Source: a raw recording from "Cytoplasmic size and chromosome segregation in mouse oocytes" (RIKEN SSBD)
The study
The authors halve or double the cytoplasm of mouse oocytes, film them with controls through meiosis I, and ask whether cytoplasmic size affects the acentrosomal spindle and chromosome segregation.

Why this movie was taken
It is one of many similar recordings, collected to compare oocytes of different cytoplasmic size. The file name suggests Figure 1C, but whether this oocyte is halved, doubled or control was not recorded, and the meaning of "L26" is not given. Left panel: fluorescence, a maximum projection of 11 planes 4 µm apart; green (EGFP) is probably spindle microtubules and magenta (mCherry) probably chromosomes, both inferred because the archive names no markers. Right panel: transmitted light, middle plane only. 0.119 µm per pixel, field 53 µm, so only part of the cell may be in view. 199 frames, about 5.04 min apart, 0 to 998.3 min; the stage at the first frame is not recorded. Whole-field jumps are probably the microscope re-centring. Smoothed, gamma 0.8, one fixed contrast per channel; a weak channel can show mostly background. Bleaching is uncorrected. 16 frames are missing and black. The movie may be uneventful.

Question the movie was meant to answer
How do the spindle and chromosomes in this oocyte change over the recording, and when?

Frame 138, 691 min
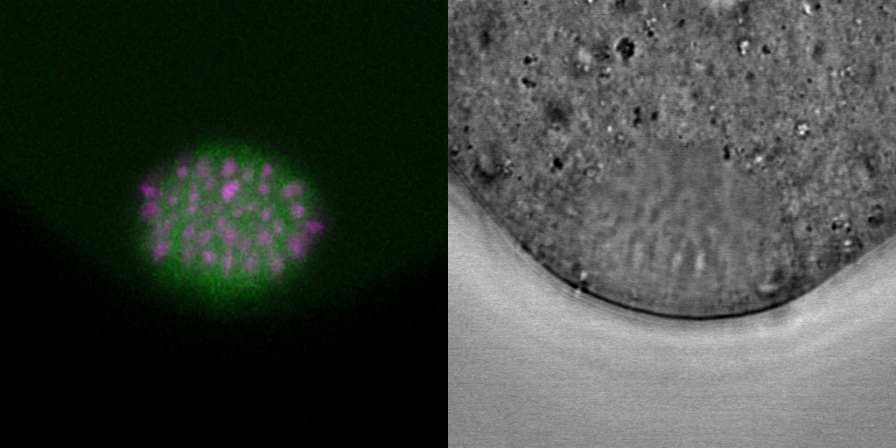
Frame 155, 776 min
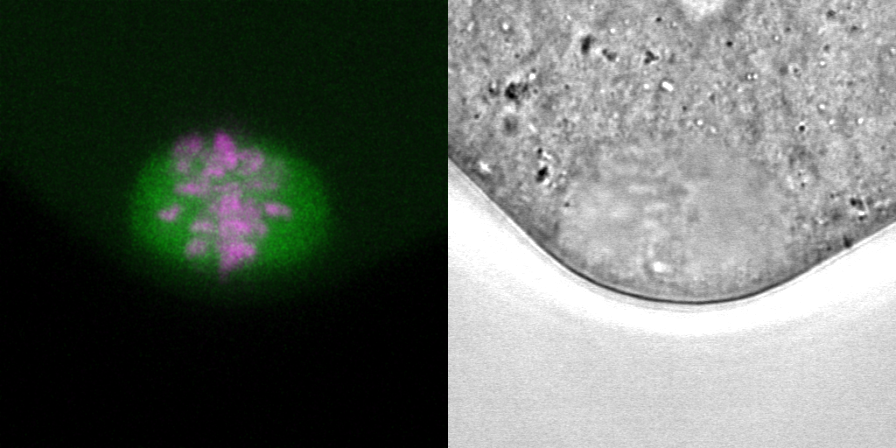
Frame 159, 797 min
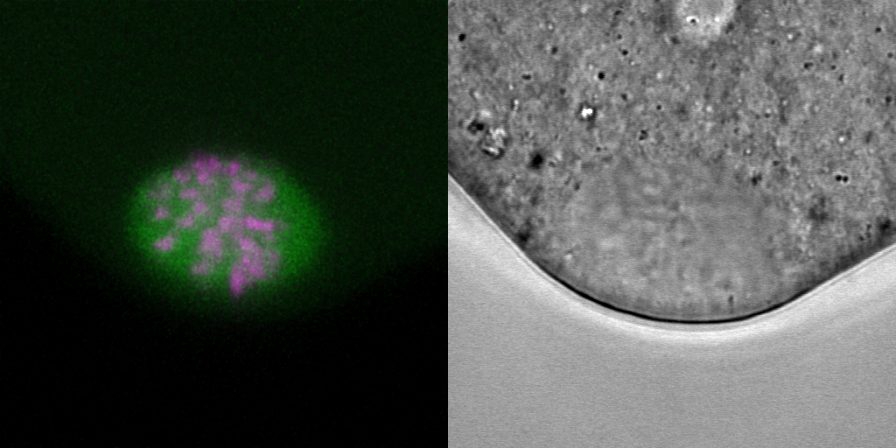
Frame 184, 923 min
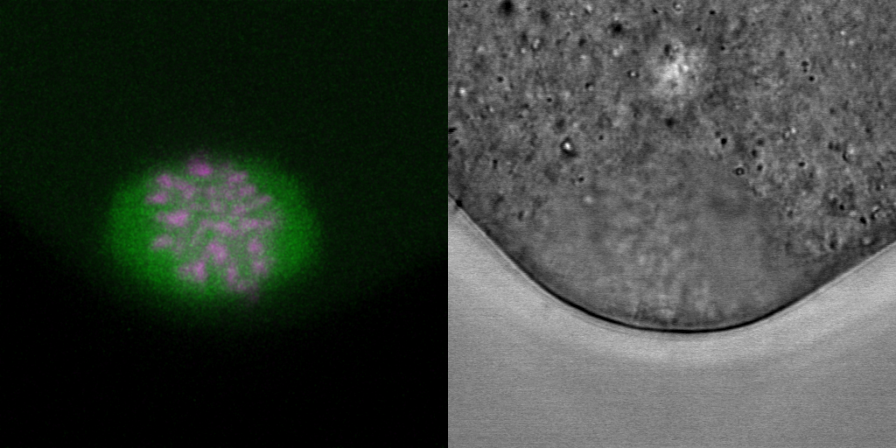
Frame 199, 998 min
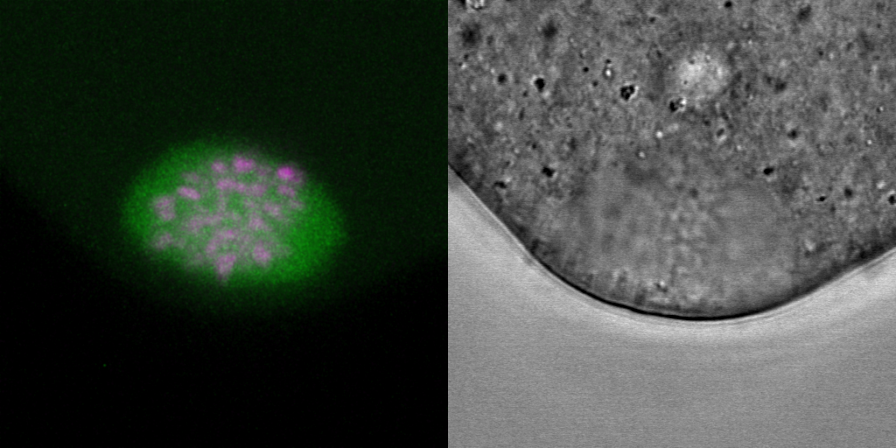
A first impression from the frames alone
The metaphase II plate is an ellipse flattened toward the cortex, not a round disc. Seen: near face-on at about 711, 817-827 and 948-968 min, the chromosomes span about 22 um parallel to the membrane and only 15-16 um along the cortical normal. Edge-on at 882 min, the plate is again only about 15-16 um along the normal. That edge-on view shows the in-plane dimension directly, so foreshortening of a round 22 um plate cannot explain the short axis. Inference: the spindle cross-section is oblate, pressed by the cortex or stretched laterally in the organelle-poor cap. Plates are usually treated as discs with rotational symmetry, and the notes do not draw this conclusion.

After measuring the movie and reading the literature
One two-nucleus egg has an oval chromosome plate
In one mouse oocyte that began with two nuclei, the nearly 40 chromosomes waiting for the second division lie on an oval rather than round plate, about 21 µm along the cell surface but only about 15.5 µm deep; two ordinary oocytes did not show this beyond what chance could give.

The deciding tests are missing: no z-stacks, no actin or force measurement, no relaxed cortex, and no second two-nucleus oocyte. The one comparison available, two single-nucleus oocytes, did not establish the effect.

The measurement itself is right for this oocyte. In meiosis II arrest its chromosomes lie on an oval beside the membrane. In 58 readable frames from 696 to 998 min the plate's depth along the cortical normal stays at 15.5 µm (SD 0.7). In the 26 frames wider than 20 µm the lateral span averages 21.4 µm, reaching about 23. In 5 edge-on frames the depth is still 15.2 µm while the plate is about 8 µm thick. The microtubule signal has the same cross-section, about 21 by 15 µm, in a spindle 24-25 µm long.

A tilted round disc does not explain this. The spots are equally spaced in both directions, and that test responds when the pattern is scaled. A round spindle would need a 47° tilt and a plate thicker than the spindle is long. Chance placement of 38 chromosomes on a round disc rarely gives so large a ratio (95th percentile 1.28), although all frames show one plate.

The reader missed that this is an unusual oocyte. Two nuclei are visible at 0 min, and 34-39 chromosome spots are resolved, against 15-21 in the other two. L8 gives plate ratios of 1.22-1.34 and L29 1.15-1.30, but 20 randomly placed chromosomes on a round disc give a median of 1.18 and a 95th percentile of 1.44. L8's spindle is not consistently flattened, and one of L29's two frames has its long axis 60° from the normal. The result is therefore 1 of 1 two-nucleus oocyte and 0 of 2 single-nucleus oocytes.

What causes the oval is untested. Cortex and dense cytoplasm may limit spindle depth, so a doubled chromosome set spreads sideways; I give this about 45%. A two-nucleus spindle that is oval for its own reasons and lies flat against the membrane is nearly as likely. While the spindle stood perpendicular to the cortex, its visible plate axis was 19.1 µm, near the 18.2 µm of a round plate of equal area, but the second axis was hidden.

The accessible record does not mention plate shape; the full paper was not reachable. The nearest printed result is that compressing somatic spindles makes plates shallower and wider, and that ploidy widens plates (PMC13661270). I found no report of a naturally oval oocyte plate aligned to the cortex. Measuring 3D stacks of both oocyte types, before and after relaxing the cortex, would decide it.

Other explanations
1. Foreshortened or tilted round disc: less than 3% (edge-on V, isotropic spacing, tilt bound).
2. Threshold, projection, stray chromosomes or chance placement: less than 5% here. Chance does remain a full explanation for L8 and L29.
3. Two-nucleus or doubled-genome origin gives an oval without cortical pressure (for example, two sets side by side): about 35%. For: clear only in the two-nucleus cell. Against: it does not by itself explain a short axis staying on the normal, though a preferred orientation of an already oval spindle against the membrane would.
4. Lateral stretching at the cap instead of compression: about 12%; not separable here.
5. Flattening on the dish: less than 5%; the short axis lies in the image plane, along the membrane normal.

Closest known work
Nearest: PMC13661270 (opened by keyword passages): gel compression of U2OS spindles lowers height about 44% and widens the plate about 30%; higher ploidy widens plates, including 26% in tetraploid porcine oocytes. Same: a wide, shallow plate; more chromosomes, wider plate. Differs: imposed compression of somatic cells; no naturally oval oocyte plate aligned to the cortex in the passages.
PMC11423871 (opened by keyword passages): mouse meiosis II plates end-on, 20 chromosomes repelling, radial outer ring; spindle outline rotated about its axis for an approximate 3D form. Differs: no plate aspect ratio or relation to the cortex in the passages.
PMC8448345 (opened by keyword passages): the meiosis II spindle is actively held close and parallel to the cortex; no flattening found in the passages.
PMC12240069 (opened by keyword passages): cortical versus central sides of the plate differ in H3K4me3; no shape.
PMC4728387 (opened by keyword passages): spindle size after nucleus transfer; no cross-section.
Left as new: one double-genome meiosis II plate with its short axis held on the cortical normal.

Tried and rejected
Could the data handling make it? Maximum projection over 40 µm can add tilt and thickness to an extent but cannot shorten V, and the tilt bound and spot spacing exclude it as the source of H. No frames are averaged; 3 of 61 in the window are missing. Automatic normals failed in many main frames of a check (zero extents), so image vertical was used. In a check, L8 frames 130-138, 148 and 160-162 and L29 116-126 picked the polar body or background and were dropped.
Against the reading: L8's spindle is near round or deeper than wide in 2 of 4 frames; L29's long axis is 60° from the normal in one of two; ratios in both lie within chance; frame 161 spacing is 1.32; V does not fall with time. Progressive squeezing was dropped because the change at frames 132-142 coincides with the spindle turning. The claim of a milder effect in ordinary oocytes, in my first draft, was withdrawn. 10 of 10 searches used; titles and abstracts only.

